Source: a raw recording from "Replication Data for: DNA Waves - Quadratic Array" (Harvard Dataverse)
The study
Cell-free polymer physics, with nothing alive or enzymatically active. Solutions of purified, stained DNA are driven by pressure through a square array of fixed micropillars and filmed. DNA length, concentration, buffer and pressure vary between recordings, to compare how the solution behaves under different conditions.

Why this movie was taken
It is one condition among lambda DNA recordings at nominal pressures from 500 to 3000 mbar. Here phage lambda DNA (48.5 kbp), 50 ng/uL in 0.1x TE, is driven at a nominal 1500 mbar (from the file name); when pressure was switched on or off is unknown. Single-panel widefield fluorescence, 10x, mid-array (inferred). Grey is DNA-bound dye (YOYO-1 per the paper); brightness roughly follows local DNA amount and illumination. Pillars (about 18 µm pitch) and walls are dark. About 1.60 µm/pixel (inferred), 225 consecutive raw frames 21.0 ms apart, 19 ms exposure, 20.31 to 25.03 s of a 45 s recording. Contrast is fixed within this movie (gamma 0.8) and not comparable between movies. Single molecules are not resolved, flow direction is not recorded, and fluid may pass several pillars between frames. The excerpt was not chosen for its content and may be uneventful.

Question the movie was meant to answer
How is DNA fluorescence distributed across the pillar array at this pressure, and does it change over time?

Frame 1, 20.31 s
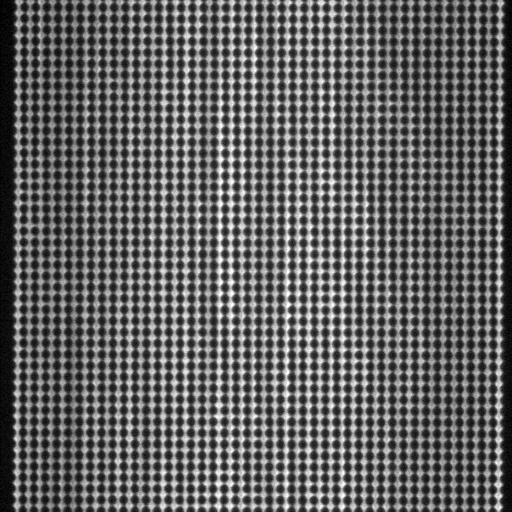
This is a physical system with no living cells: purified phage lambda DNA, stained with an intercalating dye, is pushed through fixed micropillars. Each 48.5 kbp molecule is about 16 µm long if fully extended, nearly one pillar pitch, but at rest it forms a coil roughly a micrometre across. In 5x TE, coils of this DNA begin to overlap near 100 ng/µL [PMC10893274]; the much lower salt here weakens charge screening, swells the coils and lowers that threshold, so 50 ng/µL is probably close to overlap. Flow through repeated constrictions can stretch the chains, which store elastic stress as they recoil. In other work on concentrated DNA in pillar arrays, this produces vortices trapped between pillars and slanted travelling concentration waves [PMC10603618]. The movie tests whether such patterns appear at this pressure.

DNA already fills the array from wall to wall, but unevenly. The lanes parallel to the side walls are bright and nearly continuous, while the spaces between successive pillars along them are about half as bright, as expected of slow zones if flow runs along the lanes, though gap geometry could contribute. In the upper right part, some of these gaps hold extra DNA along a slanted line, which hints at a wave-like structure. Some central lanes stay brighter over many pillars, suggesting streamwise DNA-rich strands; the dimmer flanks could be partly uneven illumination. One frame cannot establish flow or waves.

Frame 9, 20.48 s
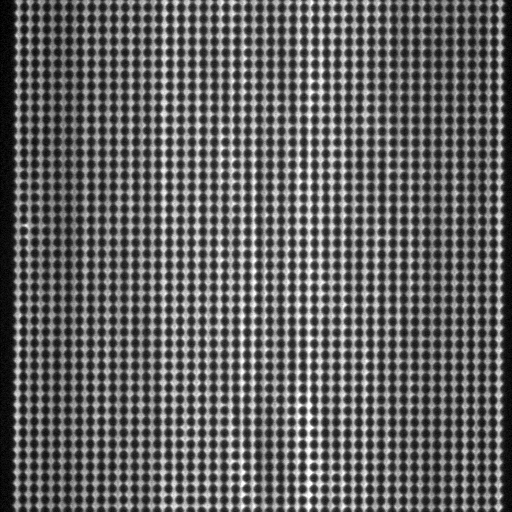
Flow carries the DNA pattern toward the upper end of the field and redistributes DNA between lanes within 0.17 s. Strands advance about 12 pillars per frame, roughly 10 mm/s, so what is in view is swept out in about 80 ms. The two adjacent DNA-rich lanes left of centre and another farther right have lost prominence. A lane four or five to the right of the midline now carries a strong strand along much of the array, with weaker ones left of it and a dimmer band between. That strand is strong in the lower and middle parts by about 20.40 s and reaches the upper end by 20.44 s.

Lambda coils diffuse well under a lane width in this time, so flow must be rearranging them. Successive parcels of unequal DNA content swept along the lanes explain most of the change; elastic stress from stretched chains may decide how much DNA each lane receives.

Fixed illumination cannot explain these switching strands, though it may still contribute to the persistently dim flanks. The slanted group of DNA-filled gaps in the upper right fades by about 20.4 s, while most gaps between successive pillars stay dim, as expected of slow zones set by the pillars.

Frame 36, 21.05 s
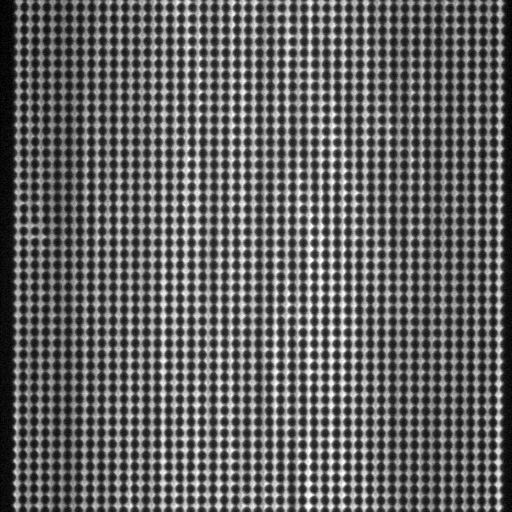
The DNA-rich strands keep being replaced as new fluid arrives every tenth of a second or so, but not at random. The lane four or five to the right of the midline stays or repeatedly becomes DNA-rich: its strand spreads into several neighbouring lanes, narrows again to one dominant lane by about 20.9 s, then loosens. Now DNA is shared among that lane and the next few to its right, while strands left of the midline are weaker. Individual strands are transient, but some lanes are favoured.

Because the pattern keeps moving toward the upper end at about 12 pillars per frame, the favoured lane must be resupplied with fresh DNA many times over. That points to a steady upstream or pillar-set bias; it is too sharp, one lane wide, to be illumination.

From about 21.0 s, gaps between successive pillars right of the midline in the upper half begin to fill with DNA along a slanted line. In other arrays, DNA accumulates in vortices held in these gaps [PMC10893274], which probably happens here, although vortices are not resolved.

Near the left wall, a few gaps stay about 1.4 to 2 times richer than their neighbours, perhaps from snagged DNA, a pillar defect or a local slow zone. The dim flanks persist.

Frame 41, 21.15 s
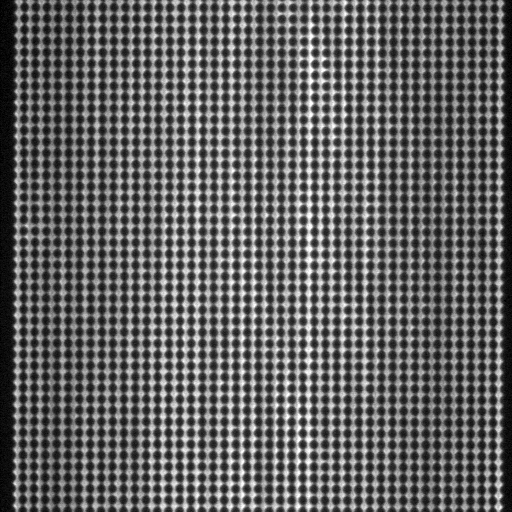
DNA builds up in the gaps between successive pillars, along a slanted band right of the midline in the upper part of the array, while the lane four or five right of the midline reclaims most of the DNA in the lanes. At 21.05 s that lane shared a broad DNA-rich band with the next lanes to its right; by about 21.11 s it dominates along much of the array, and it still does at 21.15 s. A second strand left of the midline strengthens around 21.11 to 21.13 s and then weakens.

The band of filled gaps steps about one lane to the right for every three pillars downward, and it stays nearly still while DNA in the lanes streams past at about 12 pillars per frame. A passing parcel would have moved on, so the gaps are probably slow, recirculating zones that take up and hold DNA. In other work, slanted waves come with abrupt accumulation of DNA in vortices between pillars [PMC10603618]; this looks like a local fragment of such a wave, although vortices are not resolved here.

The left flank brightens by only about 3%, so most of its dimness is not explained by such fluctuations and may be steady depletion or illumination.

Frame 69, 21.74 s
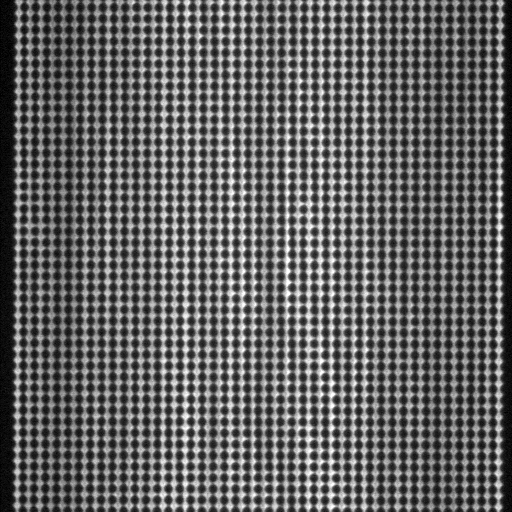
The array keeps reshuffling DNA between lanes without settling, and gap filling appears in new places. The strand four or five lanes right of the midline still leads at 21.24 to 21.28 s, joined by a second strand about four lanes farther right, and loses its lead around 21.35 s. A broader DNA-rich group re-forms around its lane near 21.45 s; by 21.55 s strands left of the midline are more prominent. Now DNA is split among several strands, and the richest right-hand lane differs along the array: one nearer the midline at mid-length, another farther right toward the lower end. Since the pattern moves toward the upper end, the lower strand is the newer arrival.

The slanted band of DNA-filled gaps in the upper right lasts until about 21.38 s, far longer than the 80 ms fluid takes to cross the field. Another appears just left of the midline near the lower end at 21.57 to 21.68 s, and a third right of the midline at the lower end from 21.72 s. All lean the same way. They are probably sets of slow zones that load and release DNA together, coupled by elastic stress from stretched chains. They remain isolated and irregular, not a repeating wave.

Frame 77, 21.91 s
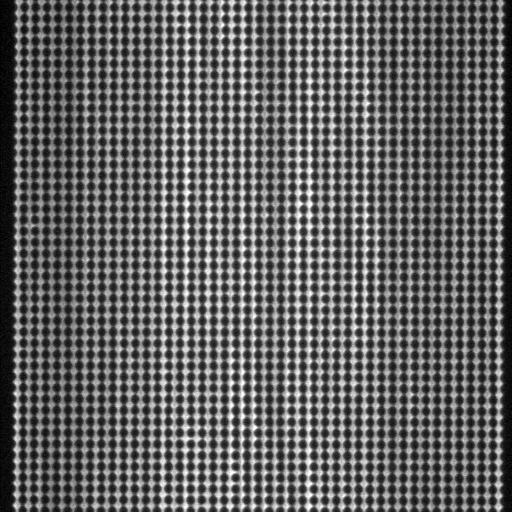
DNA-rich strands are replaced one after another from the lower end upward, because each new supply of DNA enters from below. At 21.74 s the outer right-hand lane is richest toward the lower end. By 21.76 s its strand reaches through mid-length, and at 21.81 to 21.83 s its remaining rich stretch lies progressively nearer the upper end, while a strand about two lanes closer to the midline replaces it. The order fits the steady movement of about 12 pillars per frame, roughly 10 mm/s.

Contrast between strands softens around 21.85 s, then DNA regroups into separate left- and right-hand strands, with another farther right. The lanes just right of the midline stay comparatively DNA-poor whichever strands are passing, so their deficit belongs to the lanes rather than to the parcels. Parcels of unequal concentration carried along the lanes explain the succession most simply; elastic stress may decide which lanes receive them.

Meanwhile a slanted band of gaps between successive pillars fills with DNA in the upper right part from about 21.83 to 21.93 s. It holds its place while the strands sweep by, so it probably marks slow zones taking up DNA. The pattern remains irregular, with no repeating wave.

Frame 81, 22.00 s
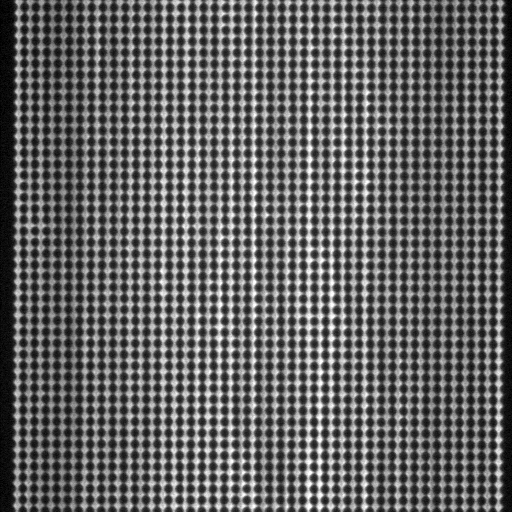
The DNA first gathers into two strands flanking the depleted lanes just right of the midline, then incoming DNA shifts the right-hand strand outward. The outer-left strand of 21.91 s moves off toward the upper end as DNA collects in one lane beside the midline and another about five lanes to its right. By 21.95 s both run along much of the array, while the lanes between stay DNA-poor.

The right strand loosens at the lower end by 21.97 s. At 22.00 s it keeps its lane in the upper part, but from mid-length downward the neighbouring one or two lanes farther right have also become DNA-rich. The change enters at the lower end because that is the upstream side: DNA patterns still move toward the upper end at about 11 to 12 pillars per frame. A parcel already offset before it entered the field explains this without any sideways crossing; elastic stress from stretched chains may have caused the offset farther upstream.

The slanted band of filled gaps in the upper right has mostly emptied by about 21.95 s, leaving only scattered rich gaps. DNA stored between pillars is therefore released again within about a tenth of a second. Both flanks stay dim.

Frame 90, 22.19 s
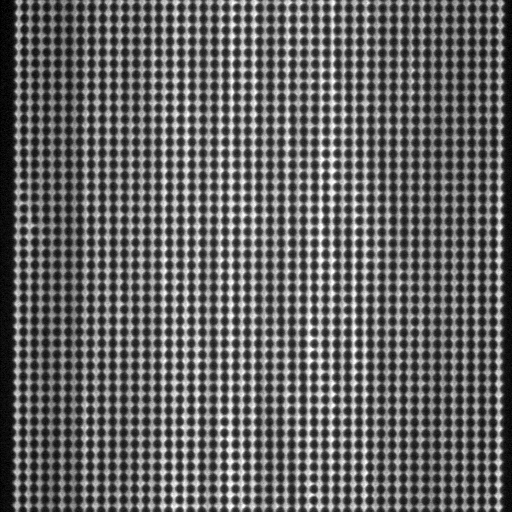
The right-hand shift is carried downstream with the flow: the lane change confined to the lower half at 22.00 s reaches the upper part by 22.04 s, as expected for a pattern moving upward at about 11 to 12 pillars per frame. The usual dominant lane, four or five right of the midline, then loses its lead to several others between about 22.10 and 22.16 s, so DNA is shared more evenly among the central lanes.

By 22.16 s it regroups into two strands set farther apart than before, one about two lanes left of the former midline strand and one about two lanes right of its former partner. Now the right-hand strand is broken along its length: its richest lane steps toward the midline from the upper end to mid-length, while lower down DNA is shared among separate lanes, so parcels of different content follow one another.

A slanted band of gaps between successive pillars fills with DNA right of the midline in the upper half from about 22.08 s and is still present. It stays put as strands pass, consistent with slow zones that take up DNA together. Lanes just right of the midline remain relatively DNA-poor. A few gaps near the left wall stay DNA-rich, consistent with a fixed snag or defect.

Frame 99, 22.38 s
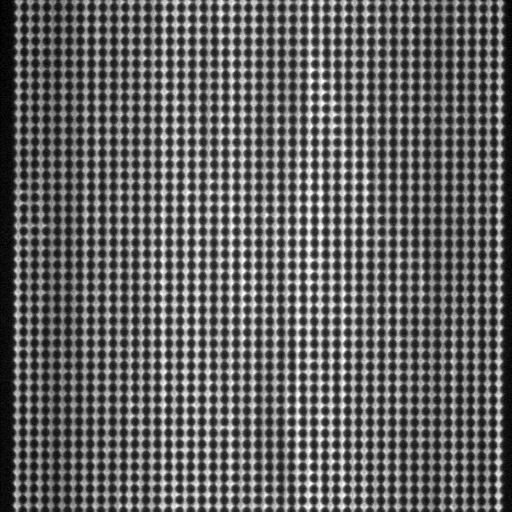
DNA on the right side gathers into one strand again, then loosens from the upstream, lower end, while the left-hand strand disperses. At 22.21 s a lane well left of the midline becomes DNA-rich toward the lower end; by 22.25 s DNA on that side is shared among several lanes. From 22.29 to 22.33 s the right-hand DNA favours a single lane, four or five from the midline. This strand is strong in the lower half at 22.31 s and reaches farther up by 22.33 s, moving with the flow at about 12 pillars per frame.

At 22.38 s that lane and its outer neighbour still lead through mid-length and above, but toward the lower end the richest lane is now two or three lanes farther out. Unequal parcels arriving from upstream explain this most simply.

Alongside the strand, gaps between successive pillars fill along slanted bands: one in the upper half lasts to about 22.31 s, and another appears there from about 22.35 s. Each leans one lane right per three pillars downward. Their location suggests slow zones that load DNA together, probably coupled by elastic stress, rather than DNA simply passing in the lanes. The lanes just right of the midline and the flanks remain dim.

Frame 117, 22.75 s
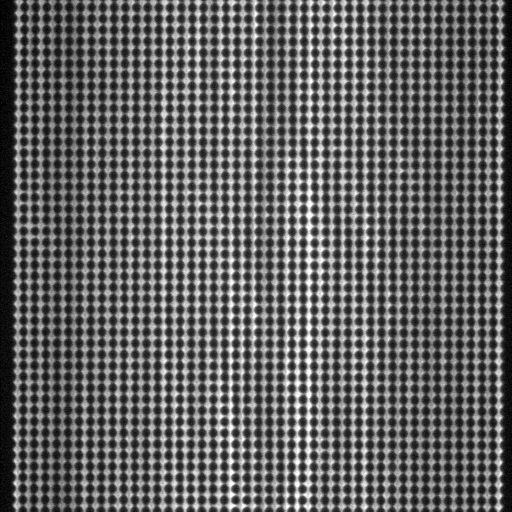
The right-hand DNA route is refilled again and again, holding longer than most earlier ones. The lane four or five to the right of the midline is DNA-rich along much of the array from 22.44 to 22.63 s. Around 22.67 to 22.69 s a DNA-rich parcel beside the midline briefly outshines it at mid-length, and by 22.75 s the lane dominates again with its inner neighbour. The moving pattern crosses the field in about 80 ms, so this span covers several replacements. One long parcel is therefore ruled out; a steady bias in how much DNA that lane receives is the simplest explanation, since it has led in most frames since 20.37 s.

Left-hand strands are less steady. At 22.75 s DNA concentrates two or three lanes left of the midline in the lower, upstream part, newly arrived. Transport continues toward the upper end at about 12 pillars per frame.

The slanted band of filled gaps in the upper right empties by about 22.48 s, and no other strong one forms in this interval. Gap filling is therefore intermittent, while the favoured lane persists without it. The lanes just right of the midline remain DNA-poor.

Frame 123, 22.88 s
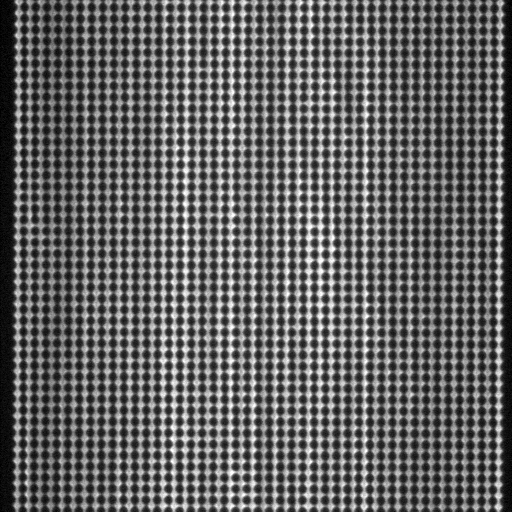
The right-hand route loses its lead as DNA arriving from upstream is shared among more widely spaced strands. Its rich stretch fills up to the upper end by 22.78 to 22.80 s and still dominates at 22.82 s. It then weakens from the lower end by 22.84 to 22.86 s, and by 22.88 s the richest right-hand DNA at mid-length lies about one lane farther out, with a weaker strand about four lanes beyond toward the upper end.

The lane two or three left of the midline, DNA-rich only in the lower half at 22.75 s, extends upward by 22.82 to 22.86 s. Another strand, six or seven lanes left of the midline, is prominent at mid-length and above by 22.88 s. These changes follow the steady movement toward the upper end at about 12 pillars per frame, so they record what enters the field rather than rearrangement inside it.

The interruption does not argue against a fixed lane preference: that lane has been the richest in most frames so far, and short lapses like this are expected when parcels of unequal content pass through. The lanes beside the midline stay comparatively DNA-poor, and no strong slanted band of filled gaps is present.

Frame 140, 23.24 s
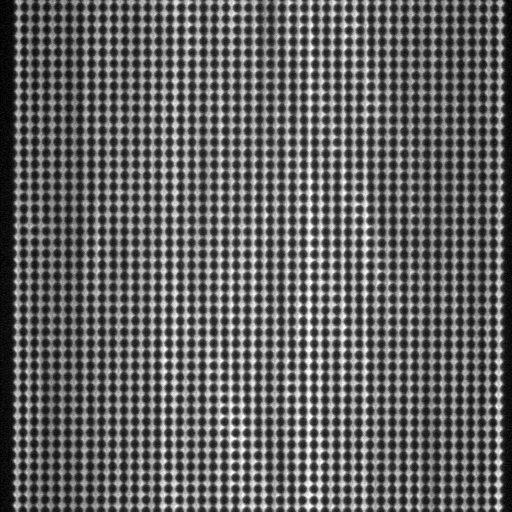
The right-hand DNA strand disperses and then re-forms in the lane that usually leads. At 22.94 s DNA is split between a lane about two left of the midline and others four to six right. By 23.01 s a strand four or five lanes right of the midline is strong toward the lower end, and at 23.05 s it extends through mid-length, carried toward the upper end with the flow at about 12 pillars per frame. By 23.24 s that lane dominates most of the array. Its repeated return after the field has been replaced many times fits a standing difference in supply or resistance between lanes.

Gaps between successive pillars also fill with DNA twice in slanted bands: near the midline in the upper part around 22.96 to 23.05 s, and a few lanes left of it in the lower part from about 23.20 s. Both lean one lane right per three pillars downward, like earlier bands. Some of the lower gaps also filled at 21.64 s, so that site is reused, perhaps because local pillar spacing favours a slow zone. DNA probably enters through vortices or sideways exchange at the gap edges; the movie resolves neither. The bands are not periodic.

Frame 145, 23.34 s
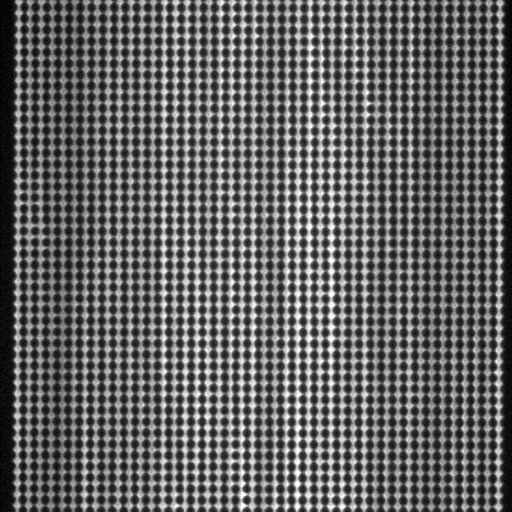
The right-hand DNA strand broadens into a group of lanes as a wider parcel arrives from the lower, upstream end. The lane four or five to the right of the midline still carries most of the DNA along the middle and upper array through 23.28 s. By 23.30 s the richest lane toward the lower end lies about two farther right, and by 23.32 to 23.34 s the shared band reaches mid-length. Near the upper end, DNA still favours the older lane. This lower-first replacement is the pattern moving upward at about 12 pillars per frame.

The slanted band of filled gaps left of the midline clears by about 23.30 s, within a tenth of a second of forming. Those gaps are temporary reservoirs: they hold DNA longer than the passing strands stay beside them, then release it. In other work on square arrays, DNA accumulates in and is shed from paired vortices in such gaps [PMC10893274], which probably explains this cycle, although single vortices are not resolved. The rich gaps near the left wall, in contrast, do not empty. Lanes just right of the midline stay relatively DNA-poor.

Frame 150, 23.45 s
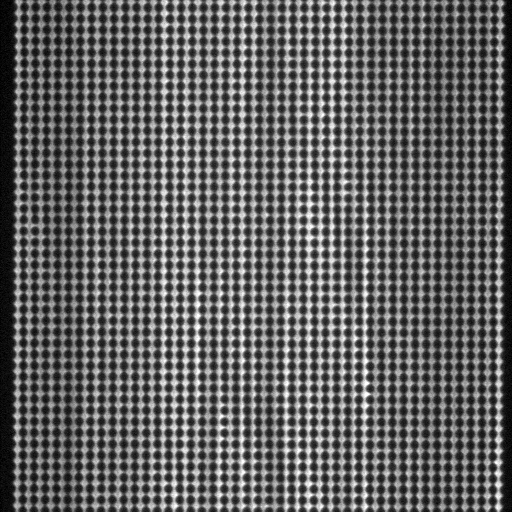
The richest right-hand DNA moves outward because a new outer strand follows the earlier band from upstream. By 23.39 to 23.41 s DNA favours lanes about seven right of the midline at mid-length. At 23.43 s a strand about three lanes farther out shows only toward the lower end. By 23.45 s it approaches mid-length, while lanes nearer the midline stay DNA-rich in the upper half.

A left-hand strand, eight or nine lanes from the midline, likewise shows at the lower end by 23.39 s, at mid-length by 23.41 s and higher by 23.45 s. These are the same parcels moving: pattern matching between successive frames is at its clearest here, giving about 11 to 12 pillars per frame, or roughly 10 mm/s toward the upper end. At that speed, the 19 ms exposure smears a compact parcel over about ten pillars, so strand length largely reflects motion.

Unequal incoming parcels explain the outward shift; the lanes fluctuate almost independently of their neighbours, so no sideways movement of DNA between them is evident. A slanted band of filled gaps is just appearing beside these lanes in the upper part. The lanes just right of the midline remain DNA-poor.

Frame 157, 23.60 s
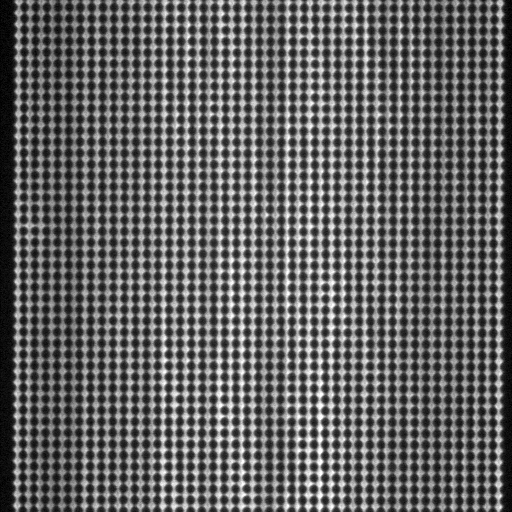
The outer right-hand DNA strand passes upward and is lost, while DNA returns to the inner right-hand lanes. The outer strand, nine or ten lanes right of the midline, approaches mid-length at 23.45 s, is strong there at 23.47 s and reaches the upper part by 23.49 s, moving with the rest of the pattern at about 12 pillars per frame. DNA then favours the lane four or five right of the midline around 23.51 s; by 23.60 s the richest stretches lie a lane or so farther out, with a strong one toward the lower end.

Gaps between successive pillars behave differently. About two or three lanes left of the midline in the lower part, gaps fill around 23.49 to 23.55 s at a site that filled earlier, and a slanted band right of the midline in the upper part holds DNA from 23.45 s to about 23.60 s. Neither moves with the strands, so parcels in the lanes alone cannot account for them; slow or recirculating zones between pillars probably hold the DNA, with pillar irregularity perhaps favouring repeat sites. Lanes just right of the midline remain DNA-poor, and the bands do not repeat regularly.

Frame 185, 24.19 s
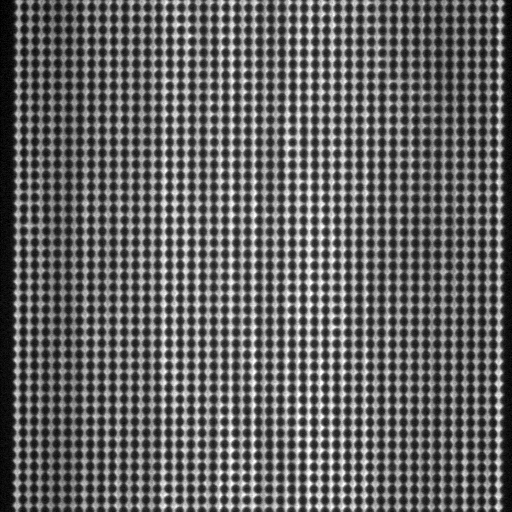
A slanted line of gaps between successive pillars abruptly fills with DNA and stays filled, the first lasting change in the recording. Between 23.87 and 23.89 s, gaps nine to fifteen lanes right of the midline near the upper end brighten together by about 30 to 70% within one frame, and they are still rich at 24.19 s. A few gaps along the line's left side dim. Fluid in the lanes is replaced every 80 ms or so, and DNA content of the adjacent lanes does not change appreciably, so DNA must be held in the gaps. The sudden onset suggests that a band like the earlier transient ones has become pinned, perhaps by a DNA clump or debris lodging there, or that flow has switched to another locally stable state; the movie cannot tell which.

Elsewhere the strands keep moving toward the upper end at about 12 pillars per frame. The lane four or five right of the midline leads at 23.70 s and in nearly every frame after, as expected from a standing lane bias. By 24.19 s a midline strand has arrived in the lower half, and a weaker one lies about eight lanes left. The lanes just right of the midline remain poor.

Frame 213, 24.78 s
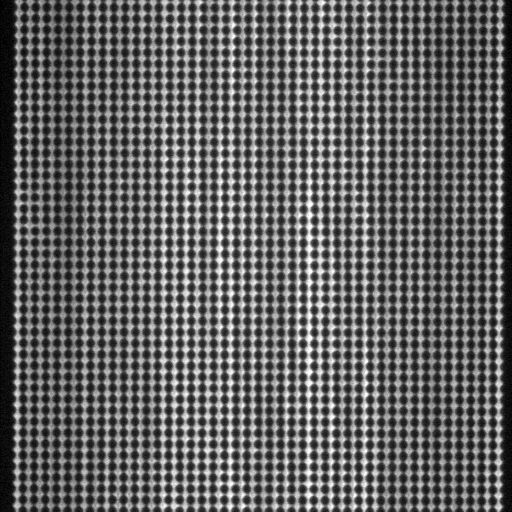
The slanted line of DNA-filled gaps near the upper right end stays in place throughout, while fluid in the lanes is replaced several times over and the strands keep reshuffling. Its gaps remain about 1.5 to 1.6 times as bright as before they filled, so the DNA there is held or constantly renewed at one site. Its extension along the slant varies, reaching farther down and to the right from about 24.50 s.

At 24.29 s a strand eight or nine lanes left of the midline strengthens and another three or four lanes left is rich near the upper end, while the usual right-hand lane loses its lead. By 24.48 s DNA is shared more evenly among the central lanes. At 24.59 s the right-hand DNA sits about one lane closer to the midline at mid-length than near the upper end. By 24.78 s the lane four or five right of the midline dominates again from above mid-length downward, with a weaker strand about three lanes left.

Parcels still move toward the upper end at about 11 to 12 pillars per frame, so the returns of that lane again point to a standing bias rather than one long-lived parcel. The rich gaps near the left wall also stay put, consistent with a fixed snag or defect.

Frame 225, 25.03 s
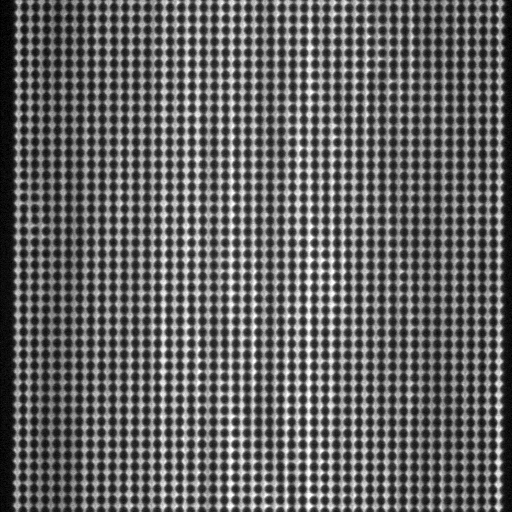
The DNA loses and rebuilds its favoured right-hand strand within about 0.2 s, ending the excerpt without a steady lane pattern. By 24.82 s the strand four or five lanes right of the midline has thinned in the lower half but persists at mid-length. DNA is then shared with other lanes, and a strand three or four lanes left of the midline rises in the lower part by 24.90 s and at mid-length by 24.95 s. The right-hand lane is rich lower down at 24.95 s, reaches the upper half by 24.99 s, and is again strong at 25.03 s. Both sequences follow the movement toward the upper end, about 12 pillars per frame.

The slanted line of gaps near the upper right end, filled since 23.89 s, remains rich at the last frame, long after any DNA in the adjacent lanes at its onset has left. A lodged obstacle or a locally stable flow state could maintain it. A separate, transient slanted band crosses the right-hand lanes at mid-length around 24.86 to 24.99 s.

DNA thus occupies two systems: strands swept quickly along lanes with fixed preferences, and gaps that take up DNA in slanted, nearly stationary groups. The latter resemble fragments of known elastic waves, but no regular wave train forms.

